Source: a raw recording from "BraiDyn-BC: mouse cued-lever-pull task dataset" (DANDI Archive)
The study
An open collection pairing cortex-wide calcium imaging with behaviour while 25 head-fixed, water-restricted mice learn, over 15 sessions, to pull a lever with the right forelimb within 1 s of a tone and hold it for water.

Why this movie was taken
It is one of many recordings, not chosen for what it shows: an awake female VGluT1-Cre::Ai162 mouse, 133 days old, training day 13. GCaMP6s in excitatory neurons reports population calcium, not single cells, through the intact skull. Olfactory bulbs are at top, visual cortex at bottom, left hemisphere on the left. Left panel: blue-excited fluorescence, fixed contrast. Right panel: blue minus violet dF/F against each pixel's 25th percentile in the clip, -6.9% (black) to +25.1% (white); some blood-flow signal remains on vessels. Each of 199 frames averages 9 raw frames (about 0.3 s); 0 to 59.4 s, no scale. Tones at 3.9 and 56.3 s (successful pulls) and 38.7 s (pull too short); water at 4.8 and 56.4 s. Lever pulling at 4.8-8.2, 10.5-12.1, 14.5-15.3, 17.8-18.0, 20.4-24.9, 27.4-27.6, 30.3-30.8, 32.4-32.8, 35.1, 39.6-40.3, 42.7-44.5, 48.2-48.9, 51.6-52.5 and 56.4-59.3 s; licks are also logged.

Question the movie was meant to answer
How, if at all, does activity across dorsal cortex relate to tones, pulls, licks, water and body movement?

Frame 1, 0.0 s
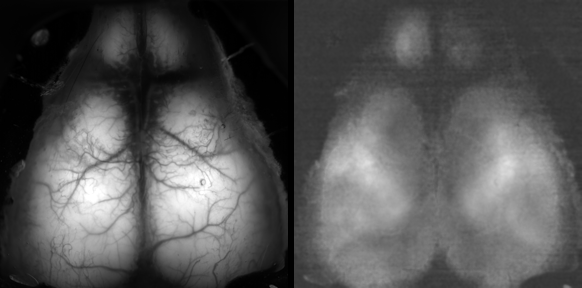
The dorsal cortex of an awake mouse is seen here through intact skull, with both hemispheres flanking the midline sinus and the olfactory bulbs in front. Excitatory neurons carry GCaMP6s, which brightens as calcium enters during spiking and synaptic input. Each cortical patch therefore sums many cell bodies, dendrites and axons, and the indicator's slow decay makes the signal outlast the firing. In the task, auditory input must lead to a right-forelimb pull, which should engage left motor and forelimb somatosensory cortex most directly. Touch, proprioception, licking and arousal, however, typically recruit much wider areas of both hemispheres. The experiment asks which of these the cortical activity follows.

Now, almost 4 s before the first tone and with no pull logged, the cortex is already active. A nearly mirror-symmetric band rises above baseline in each hemisphere, running obliquely from lateral frontoparietal cortex back toward medial parietal cortex, probably over limb and trunk somatosensory areas. Medial frontal and midline cortex are much quieter, and posterior, probably visual, cortex is only modestly raised. The symmetry suggests posture, whole-body movement or an internally generated state shared through callosal and thalamic connections, rather than a one-sided forelimb command. The left olfactory bulb is clearly more active than the right, perhaps reflecting uneven nasal airflow.

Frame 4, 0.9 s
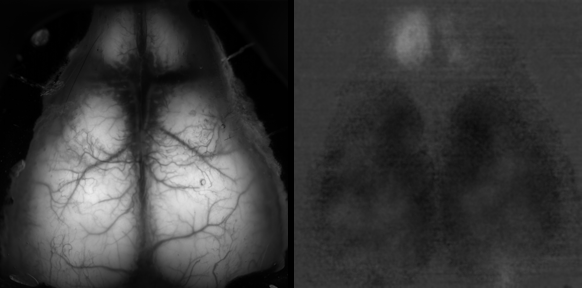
Excitatory activity subsides across both hemispheres within about 0.9 s, as if the input or internal state that sustained it had been withdrawn. Medial frontal cortex falls to baseline first, by about 0.3 s. The oblique somatosensory bands outlast it and still show faintly at 0.6 s, before nearly all dorsal cortex dips below its baseline, deepest in frontal areas. Since GCaMP6s clears slowly, population firing probably dropped abruptly at or before the start of the clip, and the bands linger partly because they held the most calcium. The dip below baseline probably means a quiet state, though incompletely removed blood-flow signal could deepen it.

The fall is nearly symmetric and comes with no tone or pull, while the load sensor under the mouse reads only 0.3 of its session average. This favours a brain-wide change such as the end of a movement or a lapse in arousal over forelimb control. The left olfactory bulb peaks at 0.3 s, after the cortex has begun to fall, and is still active at 0.9 s. It could follow the cortical cycle with a delay or have its own drive, perhaps from sniffing.

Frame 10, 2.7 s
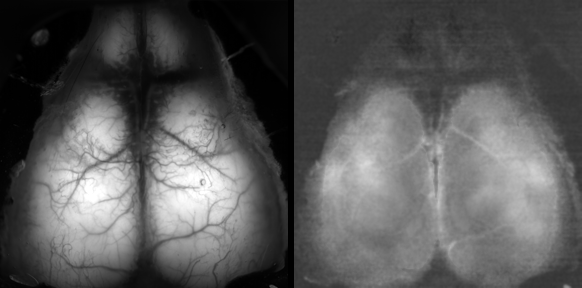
Excitatory activity first falls further in one place, then surges across both hemispheres, probably as the mouse begins to move: the load sensor averages 0.3 of its session mean over the first 2 s and 1.0 over the next 2 s. From 1.2 to 1.8 s, mirror-image anterolateral strips, probably face and forelimb sensorimotor cortex, sink well below baseline while midline cortex recovers slightly. These troughs shrink to lateral remnants by 2.1 s, so the quiet state was regional as well as global.

Nearly all dorsal cortex then rises between 2.1 and 2.4 s. By 2.7 s it is strongest laterally, with patches probably over limb and face somatosensory cortex. So abrupt a rise suits synchronous neuronal drive, perhaps thalamic and neuromodulatory input plus sensory feedback. The sinus and large vessels brighten in the same frames, however, so residual blood signal or slight motion probably supplies part of the diffuse rise; the lateral patches are the better evidence for neurons.

The surge precedes the tone and logged pull, so neither tone nor lever movement evoked it. The olfactory bulbs dip below baseline by 2.1 s, after the cortical trough, then recover.

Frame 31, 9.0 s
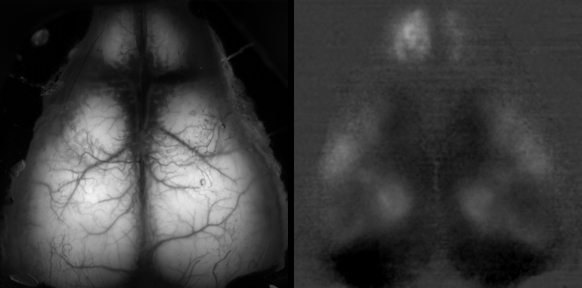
The cortex moves from a visual-area response, through a brief lull, into a sustained, bilateral body-and-face somatosensory state that begins before the rewarded pull. Left posterior, probably visual, cortex flares by 3.6 s, before the tone, so the tone did not trigger it. Limb cortex has almost returned to baseline by 3.9 s, when the tone sounds. By 4.2 s limb, visual and posterior midline cortex rise together, about 0.6 s before the lever moves. Hearing the tone, preparing the pull or an unlogged body movement could each explain this, and sinus relief shows blood signal or motion adding to its diffuse part.

At pull onset and water delivery, the left limb somatosensory band is stronger than the right, as right-forelimb drive would predict. By 6.0 s the activity is nearly symmetric, with medial patches (probably hindlimb and trunk), small forelimb spots and lateral face or mouth strips around dimmer whisker cortex. Bracing probably sustains it, since the load sensor stays above its session average through 8 s; licking can add only briefly, as contacts are logged just at 5.0-6.0 and 7.4 s. After release at 8.2 s it fades; visual cortex, already falling, is far below baseline by 9.0 s, while the face strips persist. Medial frontal cortex stays low; the left bulb grows more active.

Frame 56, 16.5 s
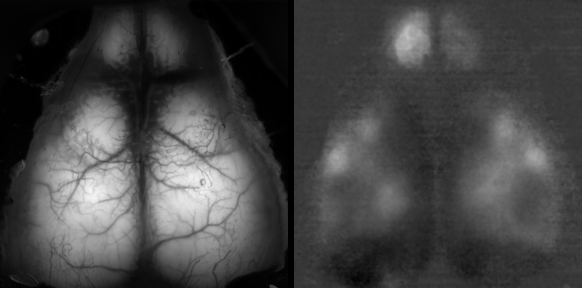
The cortex alternates between two opposed states: sensorimotor activation during pulls, and lateral quiet with relatively active midline cortex between them. At 10.2 s, just before the first of two self-paced pulls, the face strips are far below baseline while medial frontal and posterior midline cortex are raised. During that pull, by 11.4 s, limb and trunk somatosensory areas rise in both hemispheres. At 14.1 s they are deeply suppressed, leaving paired medial frontal patches, perhaps preparation or simply rest, as the load sensor falls to 0.3 of its session average from 12 to 14 s. Probable hindlimb patches, with a left forelimb spot, climb through the second pull and peak at 15.6 s, just after release, although vessel relief shows motion or blood signal adding to the earlier diffuse rise.

Neither pull had a tone or water, so movement and its feedback suffice for this pattern. After each release the face strips outlast the broad activation, with a right-sided, probably whisker, bias at 12.6 s; no lick contact is logged, so other facial movement or a slow decay of calcium is likelier than licking. The left bulb peaks 0.6 to 1.2 s after limb cortex in both cycles, so it seems to trail the cortex, perhaps through altered sniffing.

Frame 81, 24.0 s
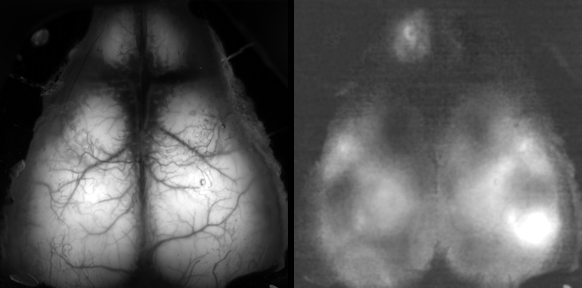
The cortex passes from widespread quiet, through a brief response to a short pull, into a staged response to a long self-paced one that ends in a strong one-sided focus. By 17.7 s sensorimotor activity has collapsed and visual areas are deeply suppressed. During the 0.2 s pull at 17.8 s, limb and face cortex jump on both sides. Limb patches stand about 10-12% above baseline at 18.3 s, after sinus relief has faded, then collapse within 0.6 s. Even a flick of the lever therefore goes with the body-wide pattern, only more briefly. Visual cortex outlasts it, still raised at 18.9 s while the face strips sink below baseline.

At the next pull's onset, 20.4 s, medial frontal, posterior midline and right whisker cortex are raised before limb areas, though vessel relief suggests motion or blood signal contributes. Limb, trunk and face areas dominate both hemispheres by 21.6 s as medial frontal cortex falls back; face strips and left bulb outlast them at 22.8 s.

At 24.0 s, right posterolateral cortex activates intensely without a left counterpart. It overlaps the right whisker area mapped in this mouse under anaesthesia and lies well in front of light-responsive visual cortex, so it is probably caudal barrel field. Left-whisker contact could explain this better than global arousal.

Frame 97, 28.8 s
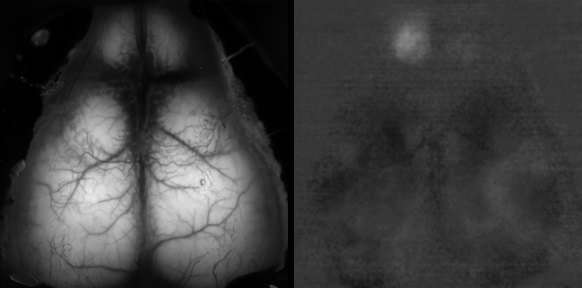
Excitatory activity withdraws to limb cortex as the long pull ends, then rebuilds from the midline before the next brief pull. The intense right posterolateral focus is largely gone by 24.9 s, which suits a brief sensory event better than sustained pulling. Paired, probably hindlimb and trunk, patches remain strong while medial frontal cortex falls below baseline; by 25.5 s only faint, right-biased limb remnants survive, perhaps partly lingering calcium.

From 25.8 s medial frontal patches lead a bilateral rise, more than 1 s before the 27.4 s pull. By 27.3 s it has spread to posterior midline, whisker and visual cortex, sparing the hindlimb patches as dim islands. The vessels do not brighten, so blood signal probably adds little. In other mice, stimulating frontal or posterior midline cortex evokes bilateral whisking (PMC5798595), so these areas may be active here because the mouse whisks, although preparation or arousal remains possible. After release, the islands fill in and left visual cortex flares at 27.9 s, but nearly everything is quiet by 28.8 s.

The left bulb is lowest during the frontal rise and peaks by 28.5-28.8 s, up to 0.9 s after limb cortex, so it again trails.

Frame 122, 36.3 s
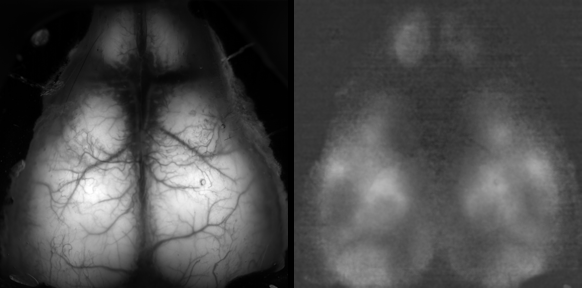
Excitatory activity twice passes from a medial frontal state into bilateral limb, face and visual activation around brief, untoned pulls. At 30.0 s, just before the 0.5 s pull, probable hindlimb and trunk cortex is deeply suppressed while medial frontal patches stand above it. At pull onset, 30.3 s, frontal and whisker cortex rise while the hindlimb patches stay dark. By 30.6 s lateral, probably mouth, foci are intense, fitting the lick contact logged at 30.4 s, and by 31.2 s limb and visual areas are active too; sinus and vessel relief shows motion or blood signal adding to the diffuse part. The sequence recurs with comparable limb strength: medial frontal and posterior midline cortex lead at 35.1 s, limb patches and face foci peak at 36.0 s, and limb patches dominate as both fade at 36.3 s. No lick is logged then, so the face activity does not need one; feedback from posture and other facial movement may drive it.

Body-wide activation therefore follows even brief pulls. Medial frontal cortex is low as the 32.4 s pull begins, with limb and face cortex already active, so its rise is not required at every pull onset. By 33.9 s cortex is mostly quiet while the left bulb stays active, outlasting it.

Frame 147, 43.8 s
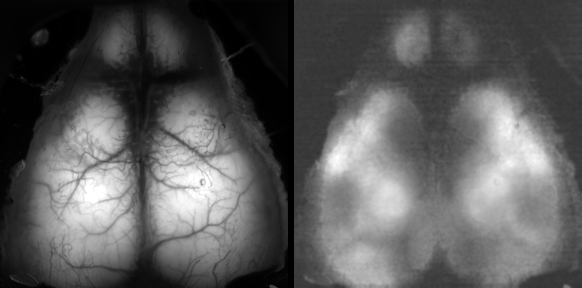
Excitatory activity swings through two full cycles of lateral suppression and sensorimotor activation, one around the tone-cued failed pull and one around a self-paced pull. At the 38.7 s tone, lateral face-forelimb strips and right hindlimb cortex are already below baseline. By 39.0 s limb, visual and posterior midline cortex all rise, and hindlimb-trunk patches are clear by 39.3 s, before the lever moves at 39.6 s. Sound, pull preparation or an unlogged body movement could each drive this, and sinus relief shows motion or blood signal adding to the diffuse part. By 40.2 s, late in the short pull, hindlimb-trunk and visual areas are strongly active on both sides.

By 41.4 s most of cortex is deeply suppressed, the face strips most of all; here they do not outlast the release, perhaps because orofacial movement stopped. At 42.6 s, just before the next pull, frontal patches and a right-biased, probably whisker, focus lead. By 43.8 s limb cortex and intense face strips replace them, without tone or water. Neither is therefore needed, and no lick contact is logged after 39.8 s, so licking is not needed either; bracing and other facial movement are likelier.

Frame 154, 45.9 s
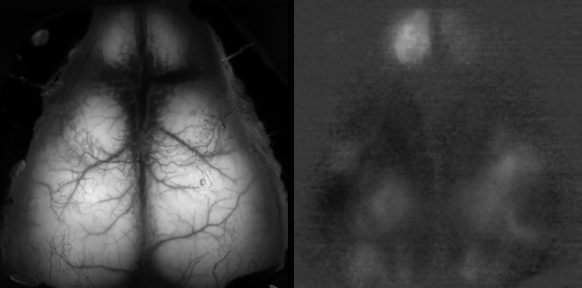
Excitatory activity withdraws from both hemispheres around the end of the pull (44.5 s), but sensorimotor areas let go in sequence. The anterior face strips, intense at 44.1 s, have weakened by 45.0 s, whereas hindlimb-trunk patches and a right limb band, ending in a probable forelimb focus, stay strong. Here limb activity outlasts the anterior face strips, unlike several earlier releases. The right focus lies ipsilateral to the pulling limb, so left-paw bracing or repositioning may explain it better than right-forelimb drive, although sinus relief at 44.4 s shows some motion or blood signal.

Medial frontal cortex sinks well below baseline by 45.6 s, deepest on the left, while limb cortex remains raised, perhaps through reduced drive or local inhibition. By 45.9 s only faint limb and visual remnants persist, with a thin right crescent bordering quieter, probably whisker, cortex; some may be lingering calcium. The left bulb strengthens as cortex quiets, again out of step.

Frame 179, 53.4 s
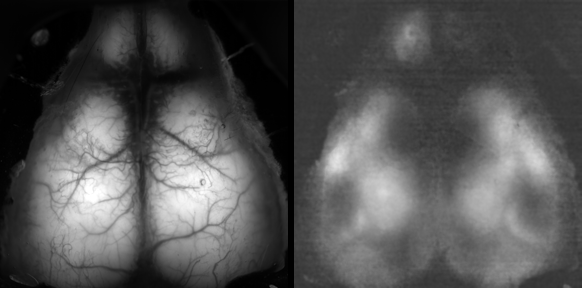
The cortex completes two more cycles around short, untoned pulls, each passing from lateral suppression to frontal or limb activity and then face activity. At 47.1 s, about 1 s before the first pull, limb cortex is deeply suppressed while medial frontal patches are slightly raised. By 47.7 s, 0.5 s before the lever moves, frontal cortex and both whisker areas are strongly active while the hindlimb patches stay dark and the vessels do not stand out. Frontal activity peaks at 48.0 s at nearly 20% above baseline. The pairing suggests that whisking begins before the pull, though motor preparation or arousal could also raise frontal cortex. Limb and face areas follow, with sinus relief adding a diffuse component by 48.6 s, and by 49.8 s face strips dominate.

At 51.0 s medial frontal and posterior midline cortex again stand out above lateral suppression. During the next pull, at 52.2 s, a limb band extends farther on the left, fitting right-forelimb feedback. After release, face strips and hindlimb-trunk patches surround dim whisker cortex; no licking is logged in either cycle.

The left bulb is low before and during both pulls but active after each, so it trails this cycle, perhaps through sniffing.

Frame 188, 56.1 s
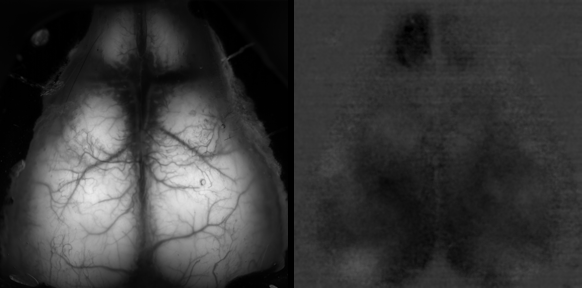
Excitatory activity drains from sensorimotor cortex, passes briefly through a medial frontal state, then settles into widespread quiet just before the tone at 56.3 s and pull at 56.4 s. Face strips and hindlimb-trunk patches fade by 54.3 s as medial visual cortex sinks below baseline. A left-biased limb remnant is still visible at 54.6 s, some of it probably lingering calcium.

At 55.2 s paired medial frontal bands, continuous with posterior midline cortex, stand out above dim limb areas. They weaken by 55.8 s and are nearly gone at 56.1 s. This rise therefore does not build steadily into the next pull, which favours a passing internal state, or preparation that was abandoned, over a motor command. A small left posterior, probably visual, focus at 55.8 s also fades.

The left bulb is strongly active through 54.6 s, reaches baseline as frontal cortex rises, then falls deeply below it. This supports its trailing the cycle, perhaps through changes in breathing.

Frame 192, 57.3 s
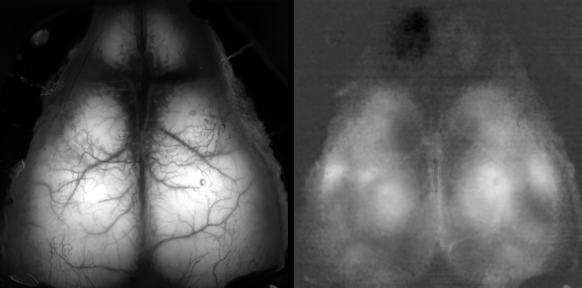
Excitatory activity leaves quiet for a bilateral sensorimotor state as tone, pull and water arrive within about 0.1 s, too close together to separate their contributions. Frontal and left lateral cortex rise first, modestly, at 56.4 s. The near-uniform rise at 56.7 s is less trustworthy, because sinus and vessel relief points to motion or blood signal.

By 57.0 s lateral, probably mouth, foci and hindlimb-trunk patches separate from this background while medial frontal cortex sinks. The patches keep strengthening to 57.3 s as the vessel relief fades, so local neuronal drive, probably from bracing, limb movement and licking, explains them better. A distinct left, probably forelimb, spot fits right-forelimb feedback, but the right limb patch is larger and stronger. This weakens my 4.8 s reading of left dominance as a signature of the rewarded pull.

The left bulb remains deeply low after a brief apparent recovery at 56.7 s, which probably belongs to the diffuse signal.

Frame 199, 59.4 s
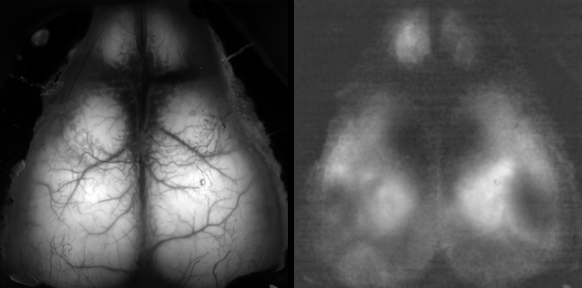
The held, rewarded pull keeps limb cortex active in both hemispheres, but the drive becomes more regional and right-dominant. The right limb patch peaks by about 57.6 s, then narrows into an oblique band reaching anterolaterally, probably from hindlimb-trunk into forelimb cortex. It stays strong to 59.4 s while its left partner weakens. Because this side is ipsilateral to the pulling arm, left-paw bracing or a postural shift probably explains it better than the pull command, and the load sensor is at 1.5 times its session average from 58 s. Fading sinus relief makes local neuronal activity the likelier source.

Medial frontal cortex sinks further, and the dim whisker territory deepens on the right, perhaps through withdrawn input or local inhibition. Face strips persist although the last lick contact is at 58.0 s, so licking alone cannot sustain them; jaw or other facial movement may. Right visual cortex, raised from 57.6 to 58.2 s, quiets by 58.8 s.

The left bulb climbs from deep suppression to strong activity by 58.8 s, before release at 59.3 s, so its rise need not await the pull's end; altered sniffing is possible.

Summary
Excitatory neurons across dorsal cortex moved between shared, largely bilateral states, and GCaMP6s summed and prolonged their activity. In one state, limb, trunk and probable face somatosensory cortex were active while medial frontal cortex was low. In the other, lateral cortex was suppressed and medial frontal cortex stood out, or nearly everything was quiet.

Limb bands were active at 0.0 s without a pull, then collapsed by 0.9 s. The first rewarded pull brought sustained limb and face activity that began by 4.2 s, after the tone but before the lever moved. Similar cycles accompanied the untoned pulls (11.4, 18.3, 21.6, 31.2, 36.0, 43.8 and 53.4 s), and limb cortex rose from 39.0 s around the failed cued pull. A right posterolateral focus, probably caudal barrel field, flared at 24.0 s. The final rewarded pull (57.3-59.4 s) became right-dominant. Thalamic input, sensory feedback and arousal probably drive these states together, and some diffuse rises include motion or blood signal.

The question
Body movement is the best match. In 2 s averages, hindlimb activity followed the load sensor closely (correlation about 0.9). With pull time accounted for it still did (about 0.8), whereas pull time added almost nothing once load was accounted for. Cortex-wide activity also followed load in four other recordings (0.6 to 0.9). Bilateral, sometimes right-dominant activity (59.4 s) likewise points to posture and bracing beyond right-forelimb drive. This is correlation, and the coarse load averages cannot give its order.

Limb cortex was active around every pull, with or without tone and water. The first two tones preceded their pulls by 0.9 s, and limb, visual and posterior midline cortex rose in the next 0.3 s frame (4.2 and 39.0 s). Hearing, preparation and early movement cannot be separated there. At the third tone, pull and water came almost at once. Licking is not needed for the face strips: they were intense at 36.0, 44.1 and 53.4 s with no lick nearby. Water's effect is inseparable from movement.

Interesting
Medial frontal cortex usually rises first and limb cortex follows 0.3 to 0.6 s later, while frontal cortex falls (26.4, 42.6 and 47.7 s). Whisker cortex tends to rise with it (47.7 s). In other mice, stimulating frontal or posterior midline cortex evokes bilateral whisking (PMC5798595), so whisking may start these episodes; preparation and arousal remain possible. I am fairly sure of the order but unsure of its cause. Whisker video, then frontal silencing, could test it.

The whisker territory stays dim inside active limb and face cortex (45.6, 53.4 and 59.4 s). On the left it matches the area that responded to right-whisker stimulation in this mouse under anaesthesia, so I am confident of its identity. Whisker input may be withdrawn, or local inhibition recruited. Touch mapping and interneuron imaging would help.

The left olfactory bulb fluctuates about three times as much as the right and follows limb cortex by about 0.9 s. In this mouse's day 7 recording the two bulbs fluctuated equally, so the asymmetry is not fixed; uneven nasal airflow could explain it. Sniffing after movement could explain the lag, as could residual blood signal. Respiration recording, naris occlusion and violet-channel checks could test these.

